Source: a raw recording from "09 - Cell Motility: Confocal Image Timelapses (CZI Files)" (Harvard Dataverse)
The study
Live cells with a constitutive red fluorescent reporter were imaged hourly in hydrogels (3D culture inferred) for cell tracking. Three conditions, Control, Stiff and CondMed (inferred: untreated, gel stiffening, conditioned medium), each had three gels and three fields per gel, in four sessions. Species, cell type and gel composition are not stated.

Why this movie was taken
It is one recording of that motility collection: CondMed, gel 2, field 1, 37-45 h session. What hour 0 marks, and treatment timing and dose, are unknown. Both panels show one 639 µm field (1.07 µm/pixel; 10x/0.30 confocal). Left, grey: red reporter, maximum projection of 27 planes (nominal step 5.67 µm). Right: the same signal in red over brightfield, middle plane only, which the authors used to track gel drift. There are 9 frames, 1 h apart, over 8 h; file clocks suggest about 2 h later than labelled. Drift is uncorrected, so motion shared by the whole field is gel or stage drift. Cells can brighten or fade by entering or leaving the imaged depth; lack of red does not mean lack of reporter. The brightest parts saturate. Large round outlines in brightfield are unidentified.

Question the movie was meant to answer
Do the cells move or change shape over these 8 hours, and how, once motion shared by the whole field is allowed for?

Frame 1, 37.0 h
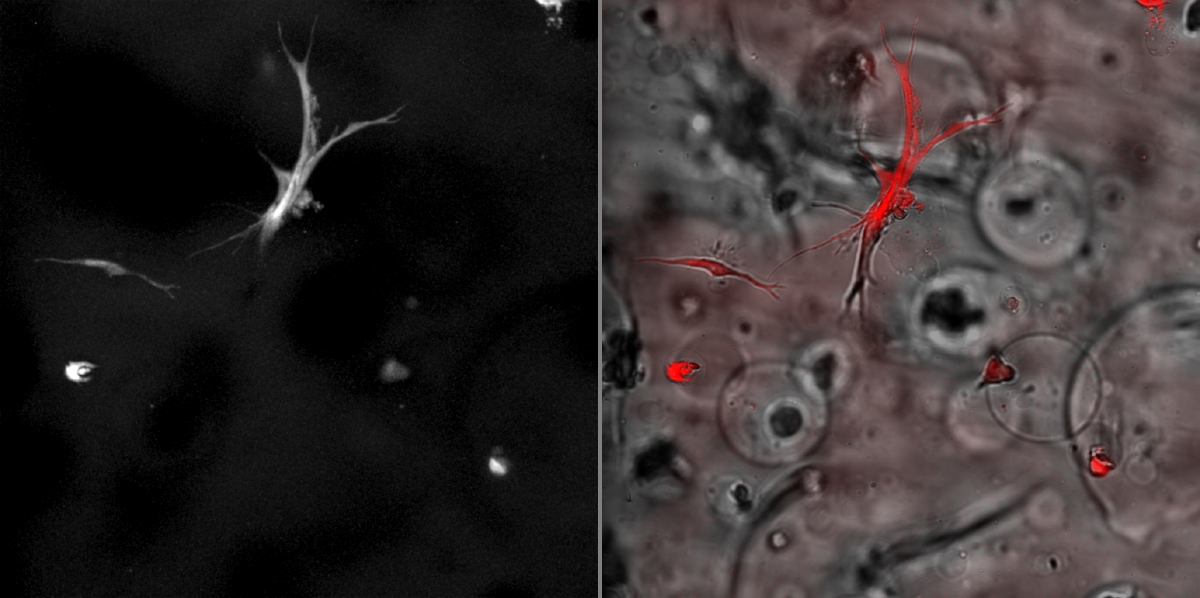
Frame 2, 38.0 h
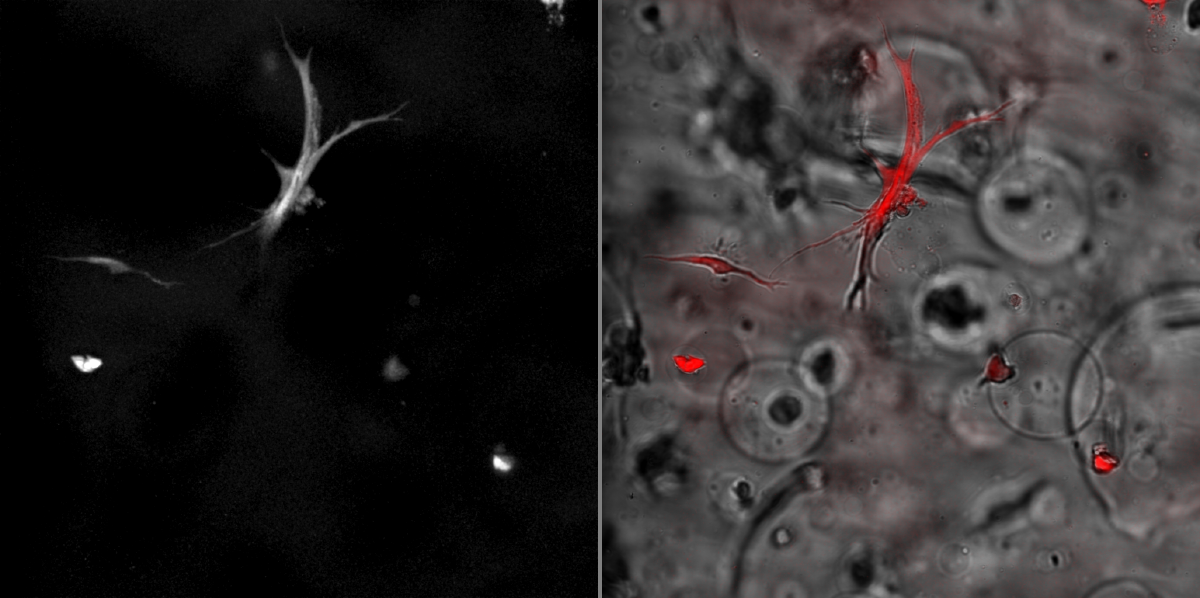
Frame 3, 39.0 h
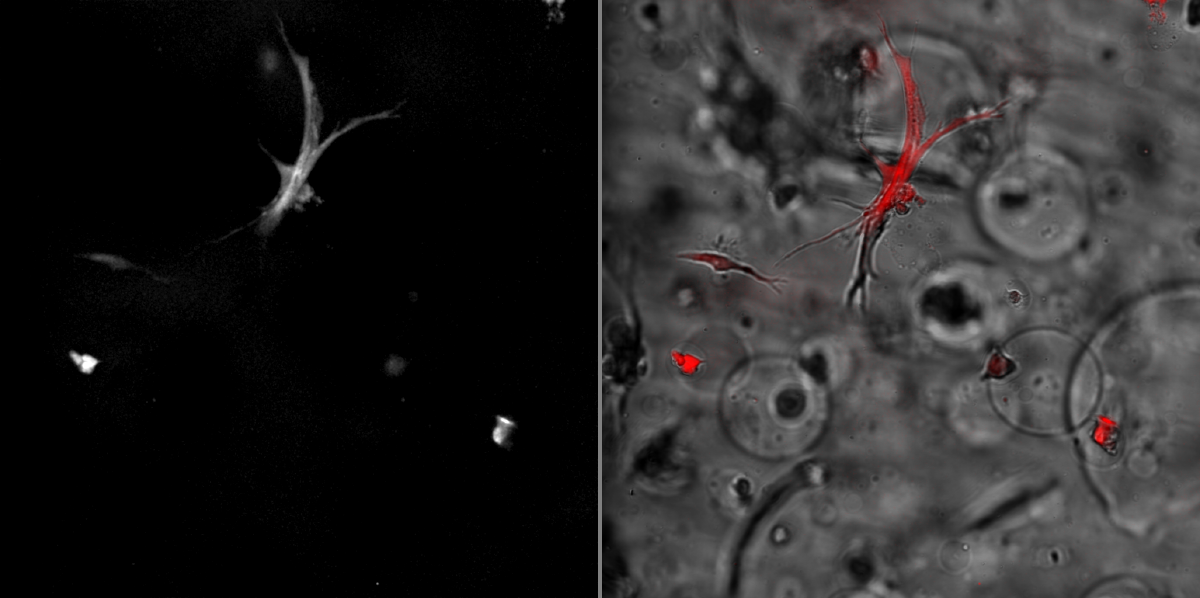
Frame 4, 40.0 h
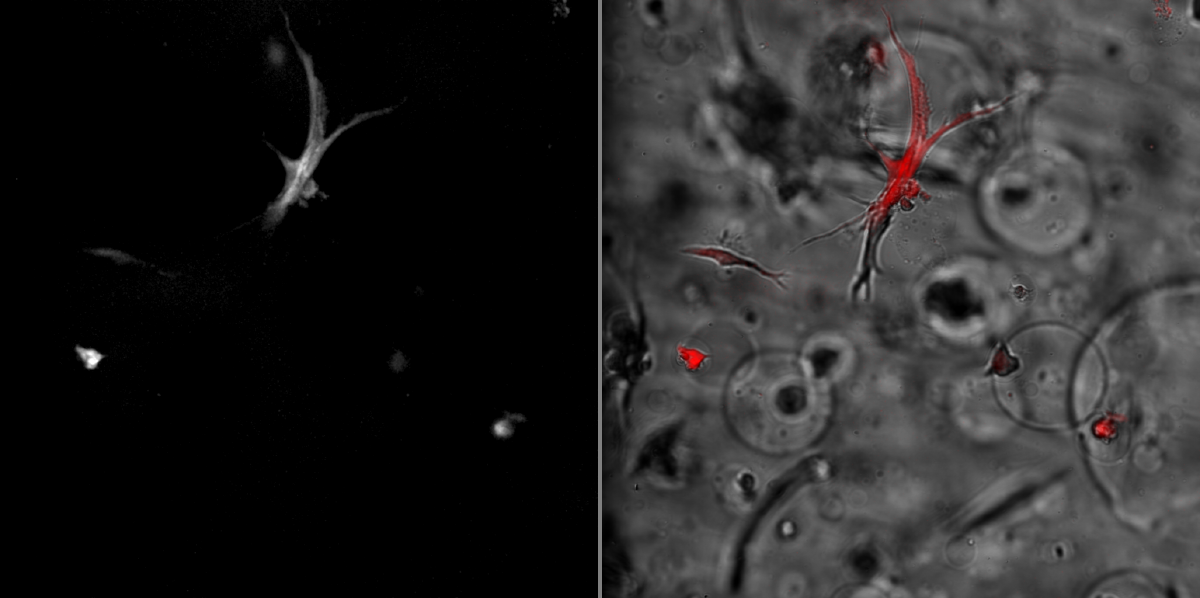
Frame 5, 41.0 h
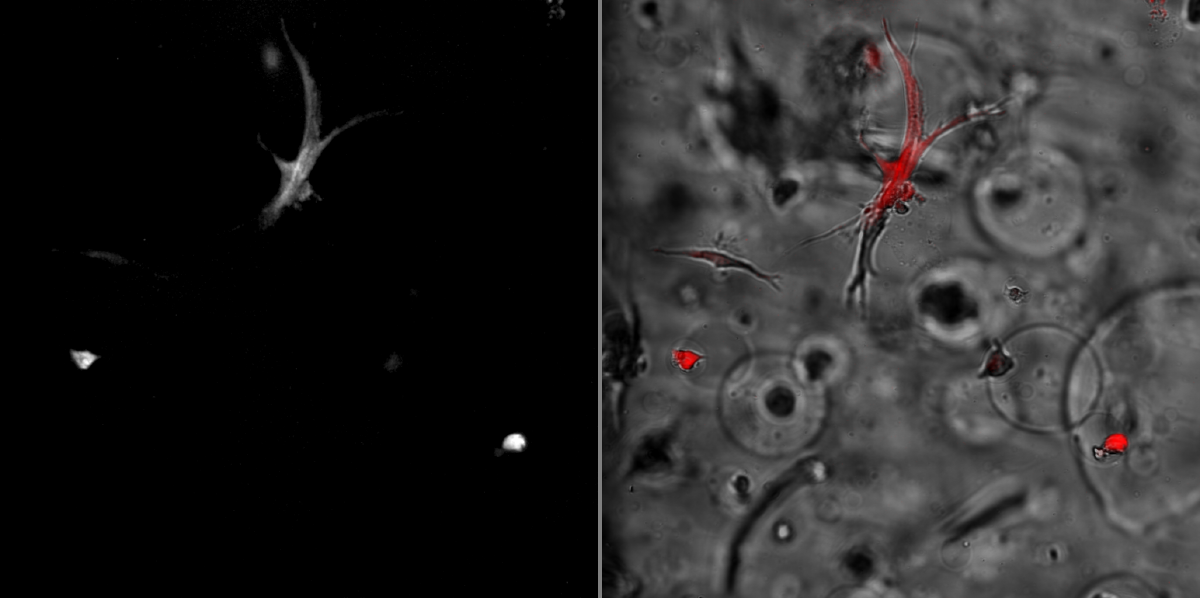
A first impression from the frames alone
The reporter-poor lower branch may belong to a second, reporter-negative cell. Seen: the lower branch is as sharp in brightfield as the reporter-rich centre, but carries almost no reporter in any projection. When the haze returns at 44-45 h it appears as a darker silhouette. Its fork also remodels on its own, losing a prong at 43 h and regaining it at 44 h. Inference: a process continuous with the bright cytoplasm should contain freely diffusing reporter, so a persistent boundary at the centre suggests two apposed cells, a diffusion barrier, or a dying compartment. The earlier caution that depth could explain this is weaker because the branch is in focus.

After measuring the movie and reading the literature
Dark branch is probably an imaging-depth effect
The lower branch of one cell is visible in ordinary light but shows little red reporter, and since an arm known to contain reporter goes dark in the same way in another movie, an imaging-depth effect is more likely than a second cell, though this was not tested directly.

The tests that would decide between one cell and two, an xz view of the raw stack, a membrane or nuclear dye, or photobleaching, could not be run. What follows is a judgement on one branch of one cell.

Seen: the branch is visible in brightfield in 9 of 9 frames, its distal part is at or near background in red, and it is a dark silhouette in the haze at 44-45 h. Two parts of the description fail. Red does not end at a fixed border: it grades into the branch at 37 h, and its half-peak point moves about 18 um towards the centre by 42 h, then stays put. The fork does not lose a prong at 43 h; it is still there and is faintest at 45 h.

The key inference was that a process visible in focus cannot be dark because of depth. A control speaks against it. In CondMed Gel1 Image2, one arm full of reporter fades from 178 to 0.2 over seven frames and then forms a dark patch in the haze, while two other arms of that cell brighten. In this movie 3 of 3 other main processes measured also lose red while still visible in brightfield, and of 9 red objects 7 dim and 2 brighten, so uniform bleaching is not enough. Reporter-poor stretches on bright cells appear by eye in 4 of 4 other movies opened; the bright-to-dark sequence was measured in 1.

Several results go against a simple depth account. The nominal 147 um stack should include the branch. The upper arm sharpens in brightfield while its red falls, and an arm of the control cell does the reverse. Red does not consistently widen as it fades. Left filament and right arm make no silhouette. The control arm blurs in brightfield as it darkens, more than this branch does. The branch is never clearly bright, and the reporter ridge along it is inconclusive. A depth account therefore needs the red signal to sample a different depth from the brightfield plane, which is untested. I put it at about 80% and a second cell at about 10%.

Projection and display could produce the appearance: a maximum projection hides depth and lets overlap look like continuity, and the floor clips weak signal to zero in frames 4-6. The record warns that focus drift is uncorrected and that lack of red does not mean lack of reporter; no paper was found. The nearest opened work, PMC11456528, reports depth-related signal loss. No new biology is left to claim.

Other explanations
1. Second reporter-negative cell, about 10%. For: distal branch never clearly bright, stays fairly sharp, and alone among 3 processes tested makes a silhouette. Against: graded edge that moves in frames 1-6; a reporter-filled arm also becomes a silhouette; no separate body or nucleus seen, though these images could miss one.

2. Diffusion barrier or dying compartment, about 4%. For: blebs beside the centre. Against: shape kept for 8 h; other arms and cells fade too.

3. Shadowing or attenuation alone, about 6%; it may contribute. For: large objects make broad dark patches in the haze. Against: it does not explain arms that brighten.

4. Uniform bleaching or global gain: not sufficient, since 2 of 9 objects brighten; a contribution to the 7 that dim is not excluded.

5. Display floor: contributes. Background is clipped to 0 in frames 4-6, so weak reporter would vanish.

6. Independent fork remodelling: not supported, since the prong is present at 43 h.

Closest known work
Nearest opened: PMC11456528 (passages), up to about 70% fluorescence loss with depth in confocal stacks of cell clusters. Same: dimness can reflect depth rather than content. Different: attenuation in thick clusters, not live arms shifting relative to the sampled depth. Nothing biological is left as new; only this example is.

PMC5943362 (passages): focal drift in time-lapse, 40 um compensated. Same: axial drift. Different: yeast and brightfield autofocus.

PMC9980292 (passages): lung fibroblasts in synthetic gels with conditioned media; related system only.

PMC5651011, PMC5709493 (search results only): nanotubes and gap junctions; relevant only to the second-cell idea.

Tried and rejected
Consecutive duplicate frames and lateral drift: checked. Uniform bleaching as sole cause: rejected. Fixed red/dark border: not seen in frames 1-6, stable in 6-9. Prong loss at 43 h: rejected. Reporter ridge in mid-branch: inconclusive. Broadening of red with fading, as a test of defocus: run on 7 segments, no consistent result. Silhouette in other processes of this cell: not found in 2 of 2. Same arm measurement detects clear loss and gain in the control.

